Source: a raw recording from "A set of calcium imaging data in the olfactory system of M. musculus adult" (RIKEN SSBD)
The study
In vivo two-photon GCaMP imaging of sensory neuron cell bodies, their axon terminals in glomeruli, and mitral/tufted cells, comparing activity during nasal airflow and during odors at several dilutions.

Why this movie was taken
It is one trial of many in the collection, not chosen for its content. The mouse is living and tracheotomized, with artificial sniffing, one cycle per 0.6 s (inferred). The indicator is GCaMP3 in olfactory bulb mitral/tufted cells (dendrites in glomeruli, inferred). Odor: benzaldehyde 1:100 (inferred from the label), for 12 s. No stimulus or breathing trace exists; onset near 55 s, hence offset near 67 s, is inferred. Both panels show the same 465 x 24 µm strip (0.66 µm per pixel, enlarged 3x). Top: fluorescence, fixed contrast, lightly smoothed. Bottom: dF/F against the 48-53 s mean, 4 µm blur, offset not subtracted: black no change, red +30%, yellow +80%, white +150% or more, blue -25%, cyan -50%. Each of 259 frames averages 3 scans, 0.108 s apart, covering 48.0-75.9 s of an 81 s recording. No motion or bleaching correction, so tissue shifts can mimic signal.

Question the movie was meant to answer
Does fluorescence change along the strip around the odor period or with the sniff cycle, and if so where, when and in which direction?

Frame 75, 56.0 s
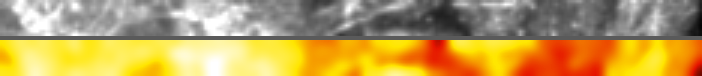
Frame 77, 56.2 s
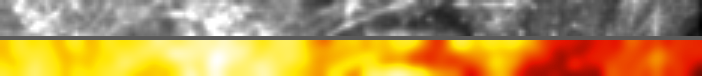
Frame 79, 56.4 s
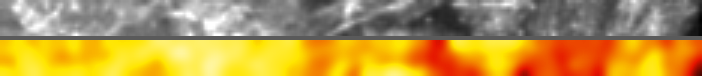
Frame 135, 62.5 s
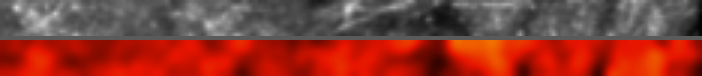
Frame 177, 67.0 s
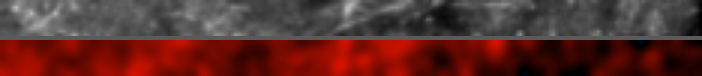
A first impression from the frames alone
A single oblique process responds late to odor, fades late and outlasts the inferred offset. Seen: the lower part of this border is one of the weaker spots in the second group at 55.9-56.0 s. By 56.8 s an oblique streak stands out there, and at 57.5 s it is among the most active structures while its surroundings have dropped. It can still be picked out at 58.3 s. At 67.9 s, when the outer zone beside it and the oblique fibres are already below baseline, a band with the same slant is still above baseline, and the tissue around it stays slightly positive at 68.7 s. The notes treat outer and inner zones as uniform blocks and do not describe this. Inference: it may be a dendrite of one cell, or of a different cell type such as a mitral rather than a tufted cell, passing through glomerular neuropil with slower and more persistent drive. Slower calcium clearance in a thick dendrite is an alternative. Established knowledge: tufted cells generally respond earlier than mitral cells, so mixed latencies within one plane are plausible.

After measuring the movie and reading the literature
Two small streaks lag their surroundings
In four of four repeats of the same smell in one mouse brain area, two small streaks (2 of 12 bright structures measured) brightened later than the tissue on both sides and kept a faint extra glow for about a second after the smell ended, but why is unknown.

What could not be tested comes first: there is no depth stack, no cell body, no other odor and no uncompressed file, so neither the cell type nor the cause of the timing can be settled.

A mouse smelled benzaldehyde for about 12 s while a strip of olfactory bulb was imaged. The first reader saw one slanted process that responded late, faded late and outlasted the odor. A slanted structure is there in gray images and in the odor signal. It separates into two pieces, and only the upper one is late; the lower one is intermediate between its flanks. The short second streak noted in passing is the stronger case.

Of 12 bright structures segmented on peak contrast, exactly two, the upper piece and the second streak, had risen less than both flanks soon after onset in four of four trials, without subtraction. For the upper piece the margin over the right flank is only 0.02-0.03 in trials 3 and 5. The second streak also trails both flanks in the sniff cycle in four of four trials, by roughly 25-48 ms; the upper piece does so in three.

After its peak the upper piece does not fade later: it matches its flanks, or is lower. During the late odor its extra signal is near zero. Then, after offset, both streaks show a small excess over the mean of their flanks for about a second: 9-18% of peak contrast in the upper piece, four of four trials, though under 2 SD in trial 3. These are again the only two of 12 with more contrast after offset than on the plateau. I earlier dismissed this on a badly drawn region. It remains modest: the upper piece is not brighter than its right flank in three of four trials, because that flank also undershoots little. So the offset claim is partly right, and persistence through the odor is not.

A mixture of the two flanks cannot be later than both, but out-of-plane light or tissue shift (up to 1 px) could contribute. A thick, slow dendrite explains lateness at both ends but not the missing plateau excess. A supralinear indicator explains the low plateau but not the sniff lag. Later drive to individual output-cell processes fits best, at about 40%. Evidence against includes poor delay fits for the second streak in two trials, rise-fall differences of similar size in control structures after subtraction, and a sniff residual near noise in the upper piece.

Diverse latencies among sister cells are known (PMC6597857). What may be new is only the lag and the brief offset excess of these two streaks, in one field with one odor. The source paper was not found.

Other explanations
(1) Slower calcium handling in a thicker dendrite, same drive: about 20%. FOR: late on rise and late after offset, weak sniff signal left in obj4. AGAINST: flank contrast during 62-66.3 s is about zero or negative (obj4 0.005, 0.008, 0.000, -0.006), where slow decay should leave an excess.
(2) Supralinear GCaMP3 with weaker drive: about 15%. FOR: low early fraction with low plateau. AGAINST: sniff lag of obj5, and an offset excess larger than the plateau contrast.
(3) Mixing of two neighbouring zones, out-of-plane light, or tissue shift: about 20%. FOR: obj4 lies on a timing and undershoot gradient and its raw offset value matches its right flank; shifts up to 1 px; the early fraction after subtraction depends on kernel size (obj4 trial 5: 0.14 to -0.10). AGAINST: a mixture of the two flanks cannot be later than both, as seen in 4 of 4 trials; a third source from out of plane could.
(4) The first reader's single, persistently driven process: about 5%. The lower half is ordinary and there is no sustained excess during odor.

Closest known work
Nearest, PMC6597857 (opened passages): artificial inhalation, two-photon GCaMP6f; mitral/tufted latencies and durations are diverse, even among sister tufted cells of one glomerulus (SD of onset about 45 ms, similar in size to the lag here). Same: timing diversity in one glomerular unit. Differs: somata and inhalation-triggered averages. Left as new: two streaks in the dendritic layer with a repeatable lag and a brief offset excess during a 12 s odor.
PMC8059884 (opened passages): neuropil, primary dendrite and tufted soma are near-synchronous, with slightly slower rise and decay in somata; speaks for compartment kinetics as a rival.
PMC5890244 (opened passages): sister M72 cells give temporally diverse responses; spikes in awake mice.
PMC6265328 (abstract only): glomeruli with functional microdomains, in sensory input.
PMC3610170, PMC3578271 (abstracts only): output-cell patterns; juxtaglomerular neurons coding odor offset.

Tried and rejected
My first version said that persistence was absent. That rested on a straight ROI across both pieces, whose ridge jumped 17 px between rows 18 and 19. Separate objects with local flanks show a small offset excess, so that statement is withdrawn. dF/F late maps favour a dim patch below the streak, which has the highest plateau; not evidence about the streak. Sniff phase after full subtraction (obj5 -88 to -133, obj4 -43 to -101 degrees) depends on the amount subtracted; only raw phases are used. Could processing cause it? Averaging 3 scans (0.108 s) cannot make one region lag its neighbours but limits delay precision; smoothing and 8-bit gray mix neighbours; the 48-53 s baseline does not enter the early fractions except as an offset; no motion correction, so tissue shift is not excluded. The objects were chosen from the mean of trials 1 and 3 for peak contrast, not timing; trials 2 and 5 were independent of that choice.

